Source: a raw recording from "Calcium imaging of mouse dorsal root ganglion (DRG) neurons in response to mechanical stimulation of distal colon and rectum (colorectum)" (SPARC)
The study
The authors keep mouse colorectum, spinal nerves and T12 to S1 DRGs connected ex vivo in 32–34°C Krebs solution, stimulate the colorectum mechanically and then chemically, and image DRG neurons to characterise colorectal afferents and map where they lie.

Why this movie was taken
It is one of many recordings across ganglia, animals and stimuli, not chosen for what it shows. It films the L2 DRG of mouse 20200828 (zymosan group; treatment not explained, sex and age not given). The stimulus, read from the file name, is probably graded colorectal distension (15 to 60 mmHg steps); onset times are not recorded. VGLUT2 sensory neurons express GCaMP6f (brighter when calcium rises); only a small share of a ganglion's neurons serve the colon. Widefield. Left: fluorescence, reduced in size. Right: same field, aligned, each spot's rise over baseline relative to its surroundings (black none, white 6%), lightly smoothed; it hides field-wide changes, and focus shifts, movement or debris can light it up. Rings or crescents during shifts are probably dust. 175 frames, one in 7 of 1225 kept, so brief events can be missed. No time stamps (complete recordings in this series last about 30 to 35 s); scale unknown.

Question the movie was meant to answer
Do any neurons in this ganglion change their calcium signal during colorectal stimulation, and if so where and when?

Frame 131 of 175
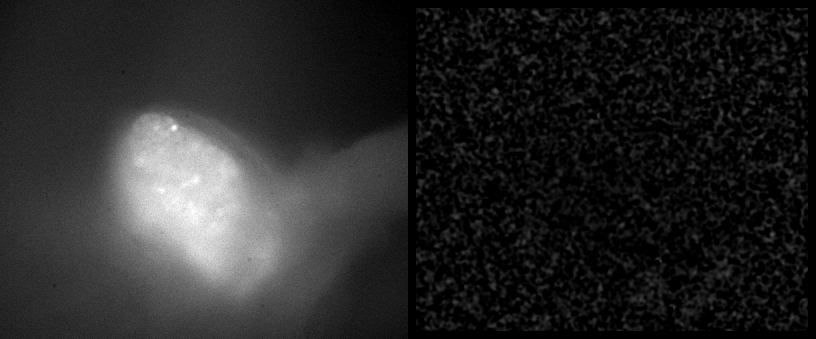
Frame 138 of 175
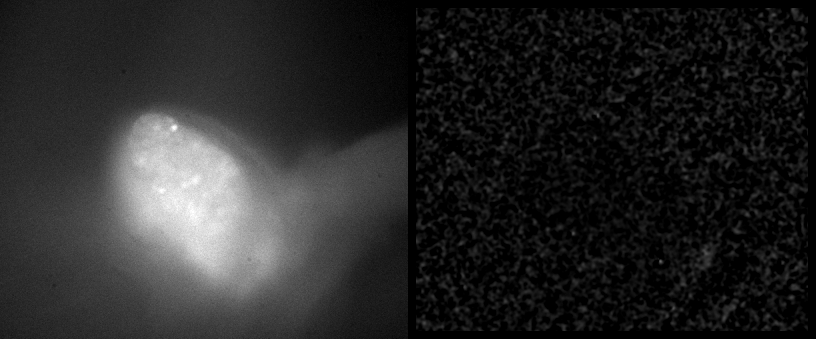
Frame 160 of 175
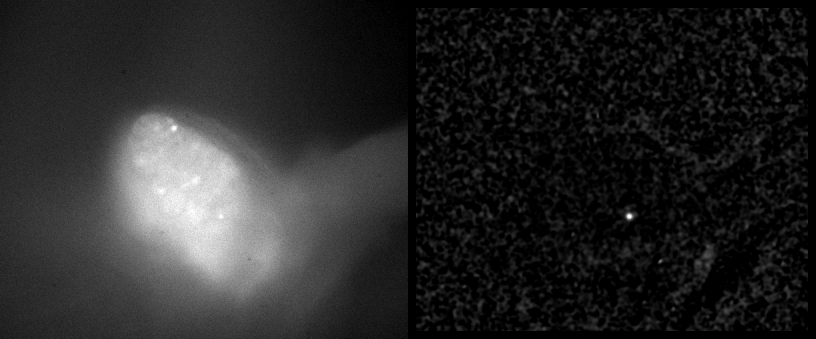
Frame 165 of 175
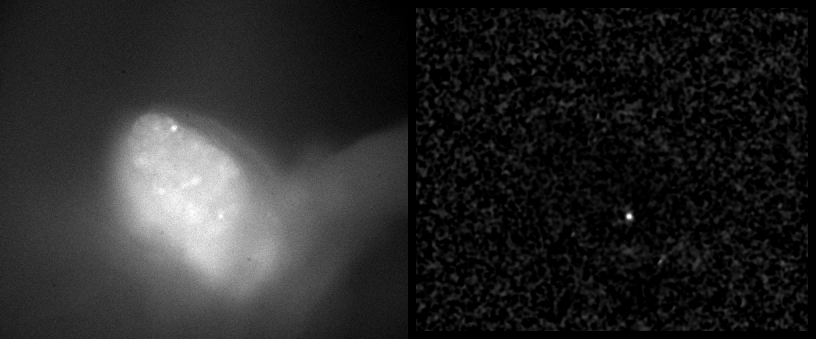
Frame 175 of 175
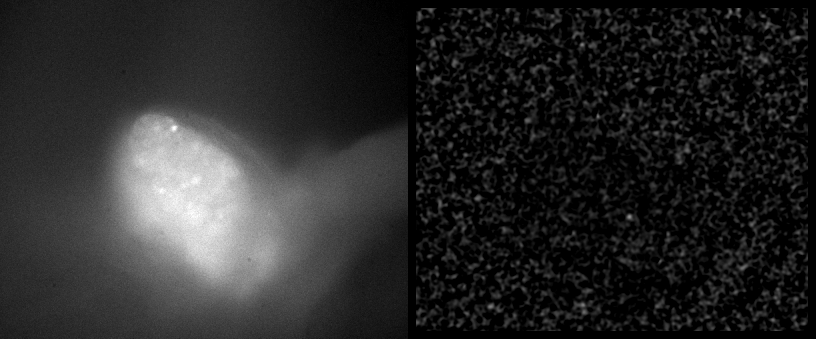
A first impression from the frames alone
One L2 sensory neuron starts firing about five seconds after the last probable distension step, having been silent through all four. Seen: a compact spot is absent at frame 155, bright at frames 160, 165 and 170 in the fluorescence as well as the change map, and weaker but in place at frame 175. The notes measured a stepwise rise to about 12% over roughly 0.7 s. The site showed nothing in the four holds. Established: slowly or rapidly adapting colorectal afferents should fire during a pressure step or at its edges. Inference: this is spontaneous bursting, a delayed after-discharge, or an afferent of another organ or tissue. The zymosan group makes sensitisation-related after-discharge worth asking about, but one cell cannot show it. Notes on a second recording of this ganglion report that the same site was active early there, so the timing is not fixed.

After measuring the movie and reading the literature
One ganglion neuron fires without a fixed stimulus time
In a mouse ganglion still wired to the colon, one nerve cell stayed dark through four probable gut stretches and lit up about five seconds after the last one ended, but in the one other recording what is very probably the same cell lit up near the start, so the late timing is more likely chance, ongoing firing than a delayed response.

What cannot be tested comes first. There is no pressure log, full-rate file, no-stimulus run, tracing or run order, so why this neuron fires is open. The count is one cell and two bursts in one animal.

The event itself is real. A soma-sized spot, flat for 155 kept frames, brightens over frames 157-160 to about 10% over its surroundings, fluctuates until frame 171 and is fading when the file ends. Its late-minus-early score is 13.9; no other place in the ganglion exceeds 1.7. It is in the raw fluorescence and coincides with no movement or change in landmark cells. Keeping one frame in seven and blur could hide brief spikes earlier, but could not create it.

Tissue jerks and brightness edges fit four 5-s steps, the published protocol. On that reading the site is quiet in 4 of 4 holds, with no change at onsets or releases, and starts about 5 s after the last release. The first reader's observation stands, with step times inferred.

The delay looks unremarkable because of the second recording. There the spot, 0.4 px away after registration, turns on at frames 11-13, waxes and wanes, and fades by about frame 100, under the same step pattern. Same-camera dust and uncorrelated residuals favour successive runs. A cell late in one run and early in the other is not locked to the protocol, and firing not tied to distension is the simplest reading (about 60%).

Several measurements go the other way. The Lyr2 burst starts about a second after the first probable step, an accident in roughly one case in nine; a second bump begins around hold 2; and its hold correlation is positive, though not significant (p 0.22). A variable afferent with delayed discharge therefore keeps about 18%. The spot is wider in Lyr2 with twice the integrated change, so two stacked neurons keep about 6%, and in that case the second movie would say nothing about the first cell.

Zymosan cannot be credited or cleared. A T12 cell in one saline mouse is active before the first step edge, but its later fluctuations recur at about the step period, so it is not a clean example of unstimulated firing.

The passages read in the paper describe evoked classes only. Spontaneous DRG activity is known from imaging (PMC11017743) and from rat colitis electrophysiology (PMC7811974). What is left is one example and a caution: a burst like this, falling within a hold by chance, could be scored as a colonic response.

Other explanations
1) Colorectal mechanosensitive afferent with variable response plus delayed after-discharge, possibly sensitised by zymosan (about 18%). For: Lyr2 onset soon after the first probable step, bump at hold 2. Against: quiet in 4 of 4 holds in Lyr1, fading in Lyr2 while probable pressure rises, a silent 5 s gap before the Lyr1 event. Not testable without pressure log and repeats.
2) Afferent of another tissue, or one driven by an unlogged event such as a gut contraction (about 15%). Fits both movies; untested.
3) Two different neurons at different depths, one per plane (about 6%). For: different spot width and integrated change, a landmark equally sharp in both (2.31 against 2.15 px), a rig able to film two planes together. Against: centres 0.4 px apart, one active spot per movie, same-camera dust, uncorrelated residuals. If true, the Lyr2 counter-evidence is lost.
4) Artefact of optics, movement, debris or processing (<1%). Against: z 13.9 against at most 1.7 elsewhere, raw panel, flat movement, stable landmarks.

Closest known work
Nearest: PMC11017743 (opened): calcium imaging of mouse L4 DRG shows spontaneous transients, mostly blocked by lidocaine on the nerve in inflamed animals; 7.9% of neurons predicted active in the saline group of its arthritis model. Same: DRG transients without stimulus. Differs: in vivo, somatic, GCaMP6s.
PMC7811974 (opened): rats with colitis have spontaneous firing (mean 0.33 Hz) in L6/S1 C-nociceptors, none in normal rats. Differs: rat, TNBS, electrophysiology.
PMC6513768 (opened): same ex vivo colorectum-DRG GCaMP6f method, L5-S1; evoked classes only in passages read; signals return to baseline in 1-2 s.
PMC6288476 (opened): review; about 33% of splanchnic colonic afferents mechanically insensitive, a share zymosan lowers.
Left as new: only that one such cell is seen in this L2 recording; no new principle.

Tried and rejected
Movement, focus, dust, clipping and duplicates at frame 157: none explains the event. Hidden rises at holds and edges: none; the same ratio does find the Lyr2 burst, the T12 cell and +3% events in L1.
Corrections: I dropped the claim that the saline T12 cell shows stimulus-independent firing. It is at +24% in frames 1-7, before the first edge (frame 8), but then fluctuates with an autocorrelation peak of 0.39 at lag 34, close to the 33-frame step period, though hold correlation is absent (p 0.71). The background correlation of 0.72 printed in a check (and its first rerun) came from a wrong array slice and is withdrawn; the corrected value is 0.05. Frame-mean and dy correlations at lag zero (0.56, 0.36) looked like simultaneous filming but vanish when steps are removed.
Step-locked spots in other6 sit on dust positions and are rejected as neural controls. A check failed; the layout of two movies was misread in a check and corrected in a check.

